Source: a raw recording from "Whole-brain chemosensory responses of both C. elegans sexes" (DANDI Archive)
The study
The authors hold adult hermaphrodites and males (NeuroPAL strain, GCaMP6s in all neuronal nuclei) in a U-shaped microfluidic trap, flow food, pheromone, odour, salt, osmotic and toxic cues past the nose in random order (each 15 s, then 45 s of buffer), and compare responses across the brain between the sexes.

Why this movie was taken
It is one recording of many in that collection, not chosen for what it shows. One adult male (20220428_m3) receives isoamyl alcohol 1:1,000,000, a weak odour, from 15.0 to 30.1 s, its first presentation in the recording; buffer flows before and after. Left panel: whole field, head on the right (nose up), tail on the left, mid-body out of view; green is GCaMP6s (brighter means more calcium), magenta a calcium-insensitive red nuclear marker. Small specks along the body can be gut autofluorescence. Right panel: the same head enlarged 2x, GCaMP6s alone in gray. 160 frames, 0 to 59.77 s, about 0.38 s apart; left-panel pixels 0.4 µm. Each frame is a maximum projection of 23 smoothed planes, so depth is lost and nuclei can overlap. Contrast is fixed; motion and bleaching are uncorrected. No neuron is labelled by name.

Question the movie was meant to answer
Does calcium in head or tail neurons change around the odour delivery, and if so where and when?

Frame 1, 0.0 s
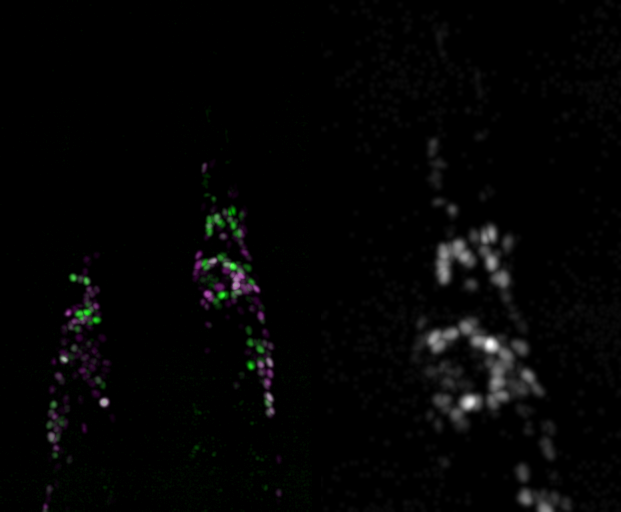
The male's nervous system is at its pre-odour baseline, with buffer flowing past the nose, and GCaMP6s reports calcium in the neuronal nuclei, a slower and smoothed readout of electrical activity. Head neurons lie in an anterior group and a larger posterior cluster, and the nucleus-poor gap between them probably holds the nerve ring, where their processes synapse. A chain of nuclei behind the head probably belongs to the ventral-side ganglia and nerve cord. The tail is densely populated, as expected in males, whose extra neurons mostly serve mating.

In other work, isoamyl alcohol is sensed mainly by the AWC pair through cilia at the nose. Odour lowers cGMP, closes TAX-2/TAX-4 channels and reduces AWC calcium, and removal lets it rebound. AWC glutamate then inhibits AIY and excites AIB, biasing forward runs or turns. The test is whether this weak dose shifts activity after 15 s, or after its removal near 30 s, in the head or the distant tail.

Activity already looks uneven: two nuclei in the posterior head cluster outshine moderate neighbours, and a few tail nuclei are strongly GCaMP-bright relative to the red marker. These cells may be spontaneously active, but one frame cannot separate high calcium from high GCaMP expression or overlapping nuclei.

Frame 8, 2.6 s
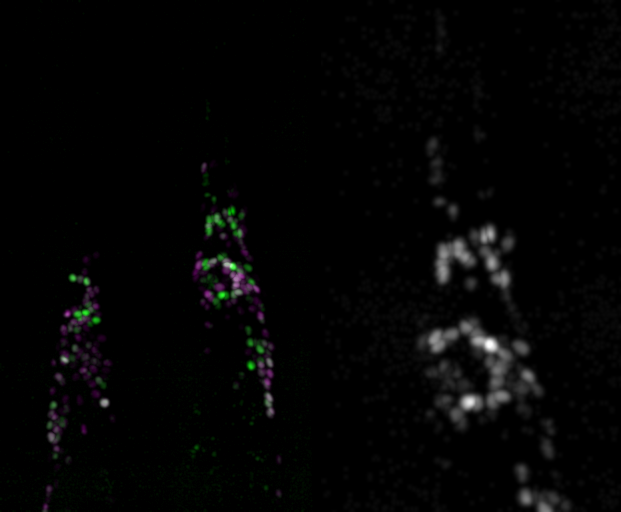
The male's neurons show no clear calcium change in these first 2.6 s; what changes is mainly the depth at which they are imaged. From about 1.9 s the nucleus beside the brightest anterior one in the posterior cluster gains roughly a quarter in GCaMP6s signal, but its red marker gains about half. A nucleus in the column linking that region to the cluster's posterior edge dims in both markers, and so does one pale tail nucleus. Calcium cannot alter the red marker, and head and tail changing together suggests that the whole animal or the focus is drifting.

The two brightest posterior-cluster nuclei keep their lead, and the bright tail nuclei lose at most about a tenth. That steadiness argues against catching these cells at the peak of a brief transient. They more likely have sustained calcium, plausible because many C. elegans neurons signal with graded or plateau potentials, or simply more GCaMP6s. This stretch is a reference only when both markers are compared.

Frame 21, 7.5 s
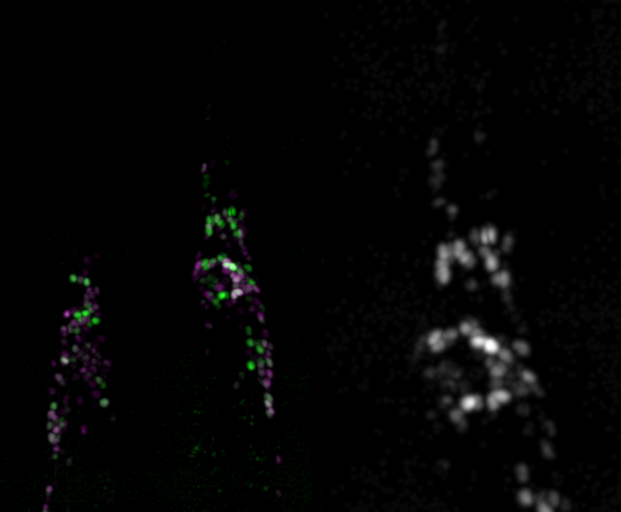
The male's head neurons keep changing in apparent depth, and this can account for the largest GCaMP6s gains before odour. The nucleus beside the brightest anterior one nearly doubles its signal between about 2 and 5 s and then levels off, still below its neighbour. A small group at the cluster's posterior edge, next to the other very bright nucleus, almost doubles by 7.5 s. In both places the red marker, which ignores calcium, climbs just as steeply and at least as early, although the nuclei hardly move sideways.

In other immobilised worms, interneurons such as AVA, AVE and RIM rise together as motor-command states switch, but such a calcium rise would leave the red marker unchanged. A true depolarisation hidden under the shift cannot be excluded, because the red signal of these nuclei soon reaches its display ceiling. Nothing here requires one.

The pale tail nucleus keeps dimming in both markers, so the same drift probably reaches the tail.

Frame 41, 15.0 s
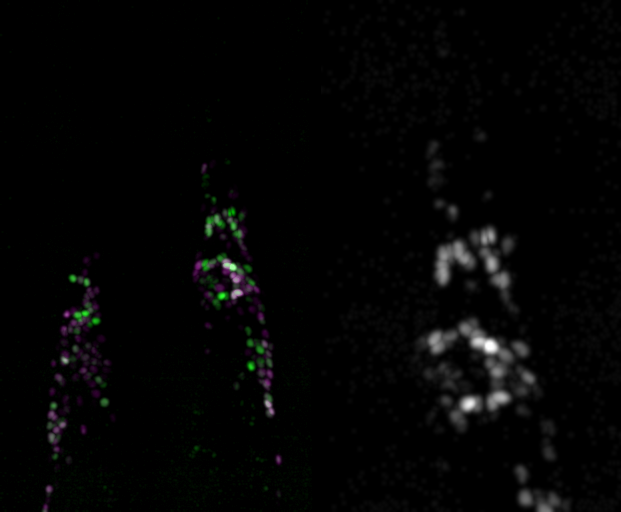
The male's head neurons settle into a nearly steady state before odour arrives. The nucleus beside the brightest anterior one keeps almost all its gain, ending within a few percent of its highest GCaMP6s level, and the posterior-edge group levels off near 10 s. The red marker flattens over the same seconds, so the drift in depth has slowed and calcium in these cells appears roughly constant.

A nucleus low in the linking column keeps fading slightly in both markers, which fits the tail end of that drift. The two brightest posterior-cluster nuclei, the anterior group and the bright tail nuclei hold steady.

Odour delivery only begins at 15.0 s, so this frame serves as the last baseline. It is steadier than the first seconds of the recording. AWC, which lies behind the nerve ring in the lateral ganglion, should lose calcium if it detects the odour. Such a fall would be convincing only if the red marker of the same nucleus stays level.

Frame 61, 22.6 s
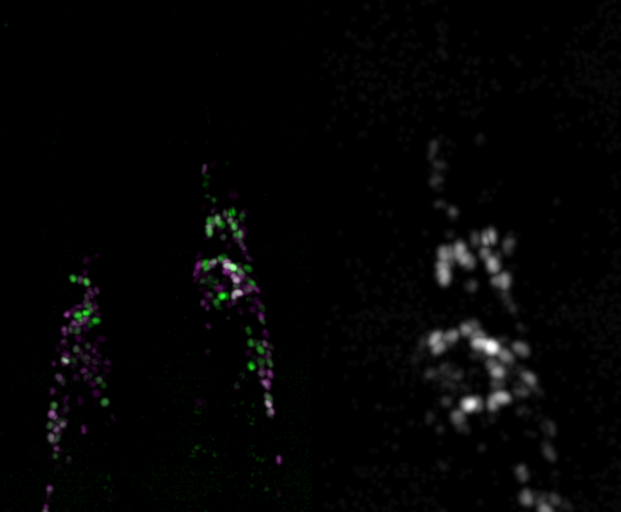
One anterior head neuron changes in step with the odour. The inner nucleus of the touching bright pair at the front of the anterior group flashes about a quarter brighter at 15.4 s, loses that gain by the next frame, then stays about a fifth below its pre-odour GCaMP6s level through 22.6 s. Its partner settles about a tenth lower, and a dim nucleus just ahead may fall too. The pair's faint red marker does not fall.

The sign would fit a neuron inhibited by odour, but AWC is an unlikely candidate because its cell body lies behind the nerve ring. The timing also urges caution. The head is nudged by roughly 0.1 µm as the flow switches, and one-frame changes are fast for nuclear GCaMP6s. A tilt under altered flow, or a cell sensing the flow itself, could produce this.

Elsewhere there is no widespread response. The two brightest posterior-cluster nuclei and the bright tail nuclei hold. The nucleus beside the brightest anterior one eases by about a tenth, but its red marker is at its display ceiling and cannot rule out a depth change.

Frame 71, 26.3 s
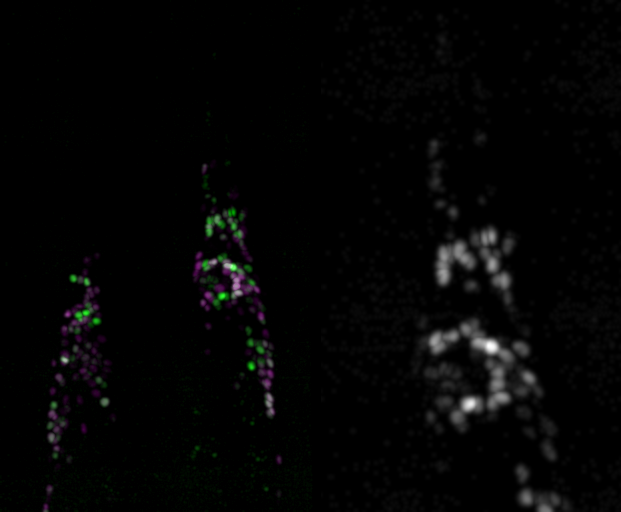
The male's head drifts in depth again from about 22.5 s, and this rather than odour probably explains the changes in the posterior cluster. A nucleus low in the linking column more than doubles its GCaMP6s signal and fills the gap above the posterior-edge group, while its red marker more than triples. The posterior-edge group loses signal in both markers, and the nucleus beside the brightest anterior one dims as its red marker begins to fall. The pale tail nucleus brightens in both. One neuron activating as its neighbours quieten would not move the red marker like this.

The inner nucleus of the bright anterior pair is different. It remains about a fifth below its pre-odour level, and the slow drift that is reshaping the posterior cluster does not visibly disturb it. Its lowered signal therefore tracks the odour flow better than the depth, whether through reduced calcium or a sustained tilt of the nose under that flow.

The two brightest posterior-cluster nuclei and the bright tail nuclei hold nearly steady.

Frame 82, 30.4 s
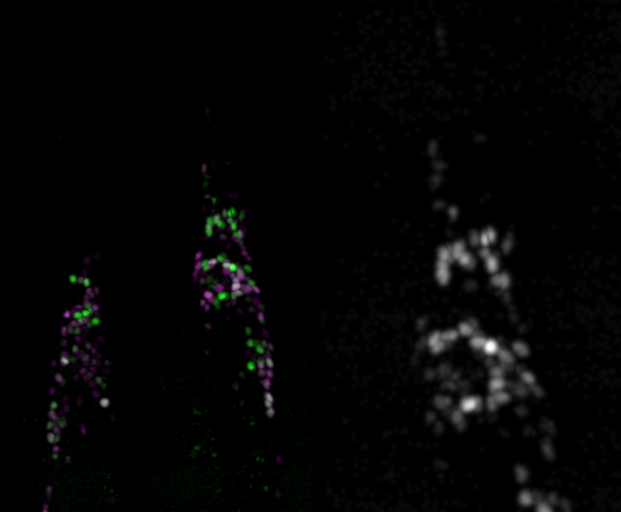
The anterior neuron that dimmed with the odour recovers abruptly as the odour ends. The inner nucleus of the bright anterior pair stays about a fifth low through 30.1 s, then at 30.4 s jumps by roughly 60 percent in one frame, well above its pre-odour GCaMP6s level. A change at both flow switches makes this the clearest stimulus-locked signal so far.

A release from inhibition, as AWC shows after odour in other work, would have this sign. Yet only 0.3 s of buffer has passed, very fast for calcium to enter, reach the nucleus and be reported by GCaMP6s. The red marker also steps in several other head nuclei in this frame, some brightening and others dimming by about a fifth, so the switch physically moved the head. Movement, flow sensing and odour sensing cannot be separated here.

Before this, the posterior cluster had continued its slow drift in depth, with linked changes in both markers there and in the pale tail nucleus. The bright tail nuclei hold, so odour did not recruit a broad population.

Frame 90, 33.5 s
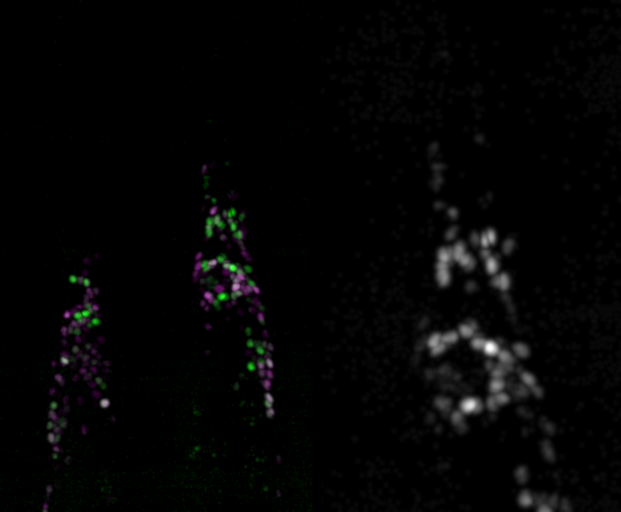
The inner nucleus of the bright anterior pair settles quickly after odour removal. Its overshoot at 30.4 s lasts about two frames, and by 31.2 s its GCaMP6s signal is only slightly above the pre-odour level, where it stays. The dimming during odour is thus fully reversed. A nuclear calcium rebound would usually build and decay more slowly, so part of the brief peak is probably the jolt of the flow switch.

The posterior cluster, where AWC should lie, shows no GCaMP6s rise that builds over successive frames. Its nuclei have returned to much the same appearance as at the start of the recording, in both markers, as the slow depth drift reaches its far end.

A nucleus at the front edge of the anterior group becomes visible from about 32 s. Its red marker rises severalfold with GCaMP6s, so the cell has moved into the imaged depth rather than gained calcium. A small AWC rebound in one dim, overlapped nucleus could still be hidden, and the bright tail nuclei show no matching response.

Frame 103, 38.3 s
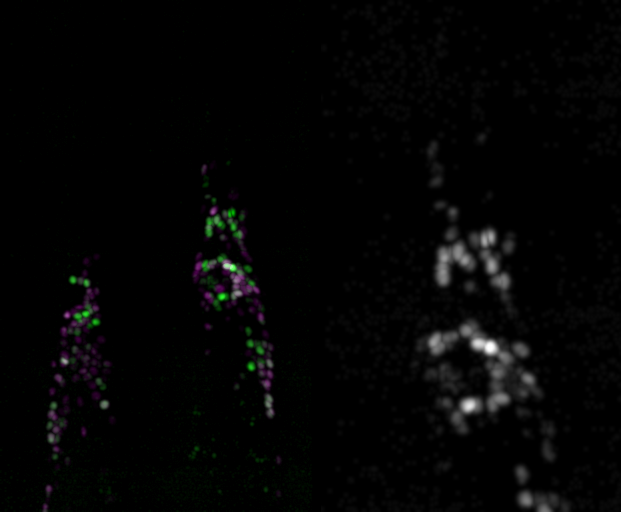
The male's head returns toward its earlier depth, and the nucleus beside the brightest anterior one brightens again as it did before odour. Its GCaMP6s signal nearly doubles between about 36 and 38.3 s, while its red marker climbs just as far and at least as early. The pattern closely repeats that of 2 to 5 s, about 34 s earlier, so a slow cycle in depth explains it better than a renewed depolarisation. A calcium rise superimposed on the cycle cannot be excluded.

The rise begins almost 6 s after odour removal, later than the AWC rebound usually seen in other work, and its red counterpart removes the main reason to read it as an off-response. Nuclei low in the linking column and on the cluster's opposite side dim in both markers, as does the pale tail nucleus, again as in the first seconds.

The inner anterior nucleus, whose dimming followed the odour, stays near its recovered level and takes little part in this cycle. The brightest tail nuclei hold steady.

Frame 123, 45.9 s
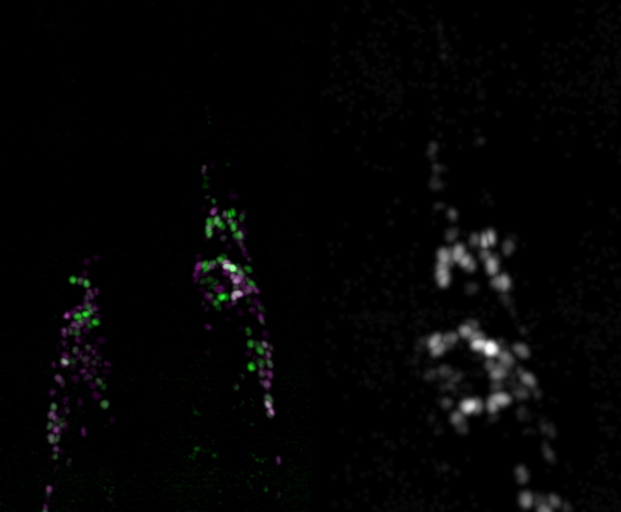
The male's nervous system shows no new response as the slow depth cycle levels off. The nucleus beside the brightest anterior one holds the GCaMP6s level it reached at 38.3 s, within a few percent, and stays below its neighbour. It rests slightly under its earlier plateau before odour, and its red marker has also reached a plateau, so steady calcium viewed at a steady depth is the simplest reading.

Other cells follow the same cycle. The posterior-edge group regains signal in both markers, one pale tail nucleus dims in both, and the nucleus that entered the imaged depth ahead of the anterior group begins to fade in both. Such linked changes in separate parts of the animal point to drift of the whole sample or the focus rather than linked neurons.

The inner nucleus of the anterior pair stays at its recovered level, and the bright tail nuclei change little. Nearly 16 s after odour removal a typical AWC rebound should have begun, so any such response was small or hidden among dim, overlapping nuclei.

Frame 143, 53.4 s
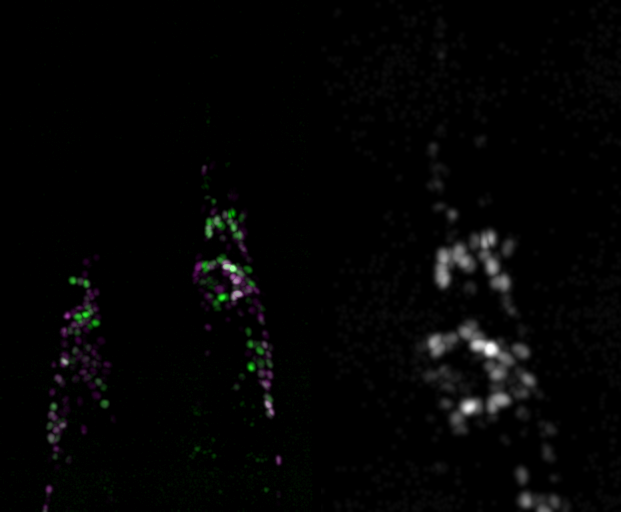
The male's nervous system stays steady more than 20 s after odour removal. The nucleus beside the brightest anterior one keeps its GCaMP6s level through 53.4 s, and the posterior-edge group, very bright nuclei and anterior group also hold, much as they did between 10 and 15 s before odour. The red marker is on the same plateau. Calcium in these cells is therefore probably near constant, with no sign of a delayed network state.

The faint nucleus low in the linking column dims slightly in both markers, leaving a gap above the posterior-edge group. The nucleus that had appeared ahead of the anterior group sinks back out of the imaged depth. Neither needs a calcium change.

The bright tail nuclei have lost roughly 10 to 25 percent of their GCaMP6s signal since the start, gradually and without a step at either flow switch. The tail's red marker has declined too, so bleaching or slow drift is likelier than falling activity. No tail response to the odour can be read from it.

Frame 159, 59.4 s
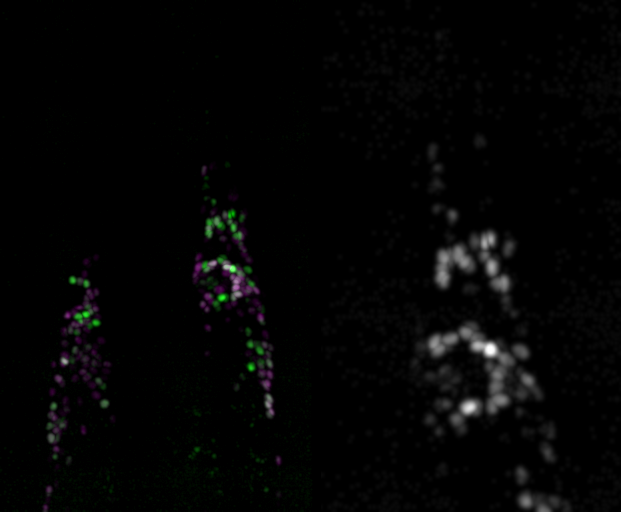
The male's nervous system ends the recording in another depth drift rather than a new response. From about 56 s a nucleus low in the linking column roughly doubles its GCaMP6s signal while its red marker more than triples. The posterior-edge group dims in both, and faint nuclei emerge in both on the cluster's opposite side. The same combination began during odour at about 22.5 s, so its return in plain buffer shows that it needs no odour.

The nucleus beside the brightest anterior one dims by about a sixth by 59.4 s as its red marker starts to fall, which the same drift explains. The two brightest posterior-cluster nuclei and bright tail nuclei change little over these seconds.

This weak dose therefore evoked no visible broad or tail response. The inner nucleus of the anterior pair remains the one bright cell with GCaMP6s changes at both flow switches. Its lowered signal during odour may reflect inhibition, flow sensing or a small tilt of the nose. Identified cells, motion correction and repeated presentations would be needed to decide.

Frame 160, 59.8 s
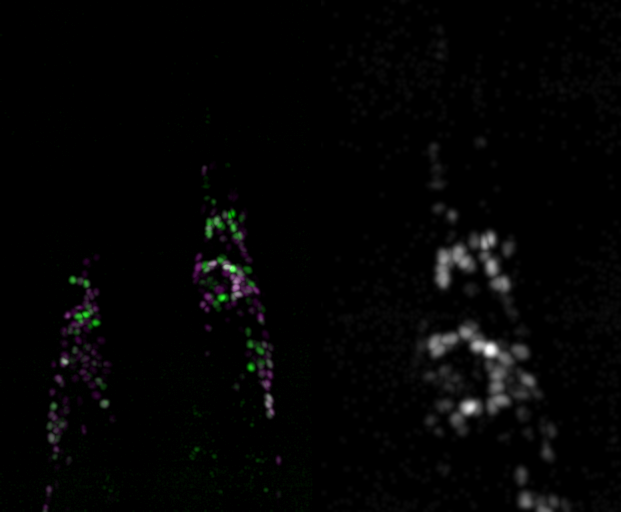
The male's nervous system does not visibly change in this last 0.4 s, which is a single imaging step and too short for nuclear GCaMP6s to show much. The nucleus beside the brightest anterior one of the posterior cluster, the anterior group, the very bright posterior-edge nucleus and the bright tail nuclei look as they did one frame earlier. A few dim nuclei on the outer side of the linking column differ by no more than frame-to-frame flicker.

The recording closes nearly 30 s after the odour ended, while the head is still in its latest depth drift. The inner anterior nucleus that dimmed during odour remains at or slightly above its pre-odour level, so whatever lowered its signal did not outlast the odour flow. No other bright cell carries a lasting mark of the stimulus that the red marker does not also show.

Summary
The male's neurons report activity through nuclear GCaMP6s, a slow readout of calcium entering as cells depolarise. In other work, AWC detects isoamyl alcohol at the nose, loses calcium during odour and rebounds on removal, and weak doses can instead excite AWB (1:10,000; PMC8600271). Here most head nuclei, including the two brightest in the posterior cluster, showed no calcium change that stands apart from movement. The bright tail nuclei faded by about 10 to 25 percent over the minute, without steps.

The most conspicuous changes, in the nucleus beside the brightest anterior one of the posterior cluster, in the linking column and at the posterior edge, followed a slow depth cycle. They brightened or dimmed together with the calcium-insensitive red marker, near 2–5, 22–30, 36–40 and after 56 s. One cell did not follow this cycle. The inner nucleus of the bright pair at the front of the anterior group stayed about a fifth dimmer while odour flowed and recovered at once when it ended.

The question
Partly answered. No broad odour-locked calcium change is visible in head or tail. The one clear stimulus-locked signal is in the anterior head: a one-frame flash at 15.4 s, a sustained dimming of about 20 percent until 30.1 s, then a jump above baseline at 30.4 s that settles within about a second. Its partner dims by about a tenth, and a dim nucleus just ahead may do the same. Whether this is calcium remains open. The edges are very fast for nuclear GCaMP6s, and the head is displaced by about 0.1 µm when the flow switches. AWC is an unlikely identity, since its cell body lies behind the nerve ring. A small AWC decrease or rebound could still be hidden, because cells are unnamed, nuclei overlap and there is one presentation.

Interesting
1. Head and tail went through a slow cycle of roughly 35 s in apparent depth, visible in both markers. Two other males recorded the same way show similar slow waves of roughly 30 to 40 s, at other phases relative to the odour. Drift of the focus or stage therefore seems likelier than muscle contraction, with moderate confidence. Tracking nuclei in the unprojected volumes would separate a uniform shift from rolling.

2. The inner anterior nucleus may belong to a neuron inhibited by the odour or sensitive to flow, or may only tilt with the nose. Its signal stayed low at one depth during odour and was restored at nearly the same depth just afterwards, so the slow cycle does not explain it. No matching cell stood out in those two other males. Confidence in a true calcium change is low to moderate. NeuroPAL identification and a buffer-to-buffer switch with the same flow would test it.

3. Several tail nuclei stayed GCaMP-bright relative to the red marker throughout. They could be tonically active neurons, perhaps in mating circuits, or strong expressers. I cannot choose between these. Identification, comparison across males and silencing those cells while watching for a GCaMP6s fall would help.

